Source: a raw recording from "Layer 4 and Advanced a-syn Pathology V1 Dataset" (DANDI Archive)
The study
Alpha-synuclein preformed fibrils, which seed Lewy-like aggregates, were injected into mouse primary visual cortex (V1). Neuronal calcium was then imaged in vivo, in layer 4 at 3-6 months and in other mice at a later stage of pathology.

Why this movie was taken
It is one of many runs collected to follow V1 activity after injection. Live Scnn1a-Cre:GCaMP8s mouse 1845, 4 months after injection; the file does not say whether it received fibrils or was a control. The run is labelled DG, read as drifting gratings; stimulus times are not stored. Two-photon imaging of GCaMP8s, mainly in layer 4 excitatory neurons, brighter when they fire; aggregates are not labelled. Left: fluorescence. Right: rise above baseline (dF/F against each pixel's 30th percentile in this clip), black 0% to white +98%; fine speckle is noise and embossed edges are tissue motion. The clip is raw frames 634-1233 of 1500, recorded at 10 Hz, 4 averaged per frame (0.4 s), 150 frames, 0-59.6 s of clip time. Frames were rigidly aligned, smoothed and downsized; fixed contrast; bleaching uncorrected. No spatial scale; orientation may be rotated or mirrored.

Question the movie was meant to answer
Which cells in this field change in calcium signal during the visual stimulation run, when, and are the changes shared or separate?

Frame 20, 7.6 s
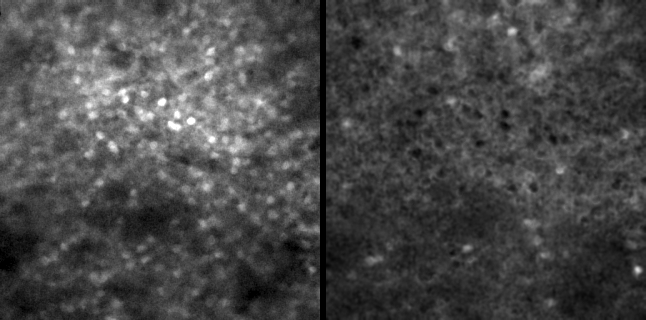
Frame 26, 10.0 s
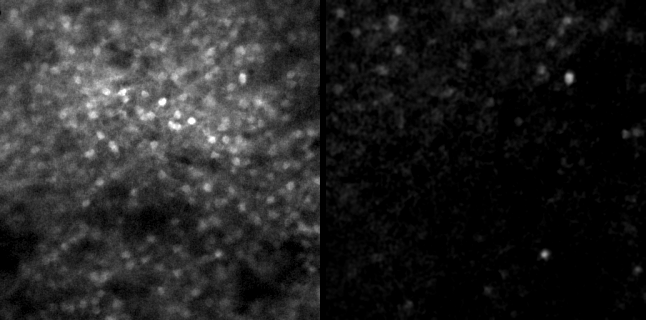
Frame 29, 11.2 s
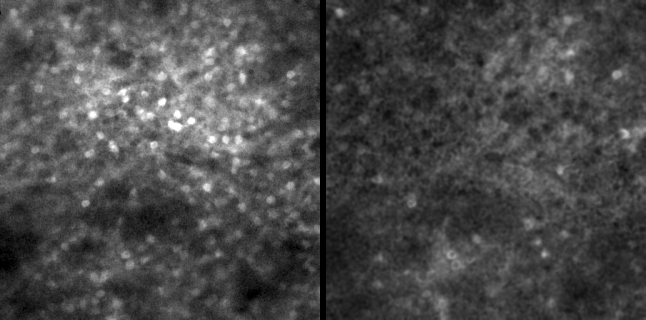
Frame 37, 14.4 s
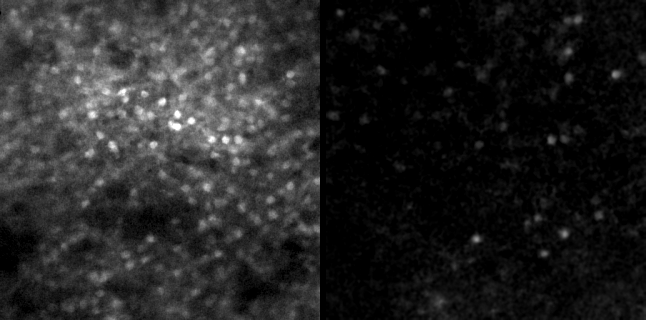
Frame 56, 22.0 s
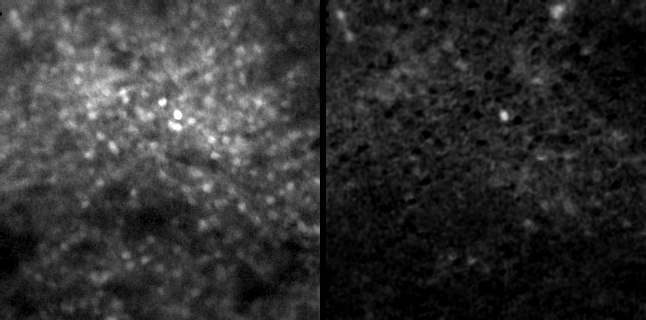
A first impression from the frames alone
The returning neuron sets and the field-wide rise seem to form one sequence whose repeat interval changes. Seen: the 3-5.6 s set returns in part at 22.8-25 s and 35-37 s, and the set near 8 s returns near 28 and 41 s. An abrupt neuropil rise follows the second set each time, at 11.2, 32.0 and 44.4 s, about 3-4 s later. The first repeat takes about 20 s and the second about 12-13 s, while order and within-sequence spacing of 4-5 s are kept. Inference: a changing repeat interval argues against a simple fixed cycle of gratings. It fits a variably triggered sequence (running or arousal bout, spontaneous ensemble replay) or gratings in a non-cyclic order that happen to repeat. The rise at 55.6 s lacks clear preceding sets, and brain position or background texture partly recurs, so three repeats are weak evidence.

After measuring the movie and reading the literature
Repeating cell groups fit a 4-second stimulus clock
In a mouse's visual cortex one group of nerve cells, and less surely a second, comes back at uneven intervals that are whole numbers of a 4-second rhythm seen in five of six recordings, which is best explained, though not proven, by gratings shown every 4 seconds in a mixed order rather than by a self-running sequence.

Neither stimulus times nor behaviour were stored and only 600 of 1500 raw frames were supplied, so what drives the pattern cannot be tested directly.

The first reader saw neuron groups returning in order at uneven intervals, each time followed by a field-wide glow. Part of this is real. A group active near 8 s returns near 28 s (14 of its top 20 cells) and more weakly near 40 s (5 of 20), with slot correlations of 0.62, 0.35 and 0.38. Individual cell bodies can be seen to match. The earlier group, near 4 s, is weaker (7 of 20 cells each time; 0.22, 0.40, 0.11) and disappears when each slot's starting level is subtracted.

The glow is not a distinct third step. The rise at 11.2 s is like its neighbours at 7.6 and 9.2 s, and cells active during the three chosen rises do not match (mean r 0.05). Against that, the neuropil maps at 31 and 43 s are alike (0.88). Part of the glow may be out-of-focus light or screen light, because it does not fall to zero in dim tissue; but it scales with tissue brightness, and the display baseline exaggerates dim regions.

The main result is a shared period. Field brightness peaks at 4.0 s in five of six recordings, from all four mice. Cell activity after local neuropil subtraction peaks there in three of six, this movie included. The repeat intervals of 20 and 12 s are five and three such periods. I infer gratings every 4 s in a mixed order: cells tuned to a direction return when it is shown again. The reader listed non-cyclic gratings as an alternative; that alternative is favoured over one sequence with a changing interval.

Several measurements limit this. The rhythm's phase is not reliably locked to acquisition start (p = 0.13). The 6-month movie of this mouse lacks the rhythm (p = 0.50) yet has recurring patterns. Frame-to-frame pattern change shows no 4-s rhythm. The first group precedes the second three times, more than permuted orders give (p = 0.0075) or than other slot triplets given the second group (p = 0.03). But the sets were chosen after viewing, and a pattern like the 36-s one at 18.8 s is not followed by the second group. A constrained grating order would do the same. Arousal may enlarge some rises; this is untested.

Reliable, coherent neuropil responses to pseudo-randomly ordered gratings are published (PMC5519560), and V1 populations code direction (PMC4338011). The record holds no analysis. Nothing here bears on synuclein, because treatment is unknown.

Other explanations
1) Endogenous, variably triggered sequence or replay. For: A-B order (p = 0.0075 searched; p = 0.03 given B). Against: intervals are whole ticks of a period common to all 4 mice; A-like activity at 18.8 s lacks B; no somatic third step. About 5%. An internal sequence paced by the stimulus is not excluded.
2) Arousal or running. For: rises at 32.0, 44.4, 56 s are the largest, and a misaligned frame at 43.2 s (r 0.941) precedes the largest. Against as cause: shared 4.0-s period. No behaviour record. About 5% as the trigger; a plausible gain modulator (inference).
3) Focus or position recurrence. For: A vanishes on pre-slot subtraction; sharpness partly 4-s periodic. Against: B survives regression of shift and sharpness. About 5% as main cause, more for A. Z-focus itself is untested.
4) Screen light leaking into the detector, giving a field-wide 4-s signal. For: in this movie the 4-s amplitude has a positive intercept (0.013) at zero displayed baseline, and the 32.0-s rise has a large one (0.082); the display floor explains only part. Out-of-focus neuropil would do the same. Against: amplitude grows with tissue brightness (0.016 to 0.043) and varies in space (CV 0.33); neuropil-subtracted cells also carry 4 s. Can contribute to the rise, and would still imply a stimulus clock. Cannot explain set B.
5) Simple fixed grating cycle. Against: no consistent lag. About 5%.

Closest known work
PMC5519560 (opened), the nearest: drifting gratings in pseudo-random order in mouse V1 evoke neuropil responses more reliable than neighbouring cells and coherent to >=200 um. Same: field-wide neuropil responses with variable somatic ones. Differs: layer 2/3, OGB/GCaMP6s, 0.5-0.6 s gratings with 1.5 s gaps, known stimulus times, no synuclein. Left as new: only the A-before-B regularity in one clip.
PMC4338011 (opened passages): awake V1 populations, gratings in 8 directions for about 3 s, 8 repeats. Differs: known stimulus times, no synuclein.
PMC8376248 (not opened): layer 2/3 ensembles in spontaneous and evoked activity over weeks.
PMC7092962 (not opened): visual responsiveness rises towards layer 4.
PMC8643497 (opened): cortical dysfunction after striatal PFF; my search words hit only its reference list.

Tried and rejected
- Withdrawn: that the 4-s rhythm is locked to acquisition start (p = 0.13 and 0.32).
- First slot analysis without high-pass was dominated by slow drift near the diagonal; redone.
- Pattern-change autocorrelation and within/between-slot similarity did not single out 4 s.
- Fixed cycles (4-44 s lags): negative.
- C as a recurring cell set: rejected.
- Could processing make it? Averaging 4 raw frames gives 0.4-s bins and cannot by itself make a 10-bin rhythm (inference). The clip shows 600 of 1500 frames, so the count of three repeats is limited by the excerpt. The 30th-percentile baseline and contrast floor exaggerate rises in dim tissue (the lower field doubles at 32 s), making the rise look more field-wide. Rigid alignment cannot correct z-focus. I worked from 8-bit contrast-clipped frames.

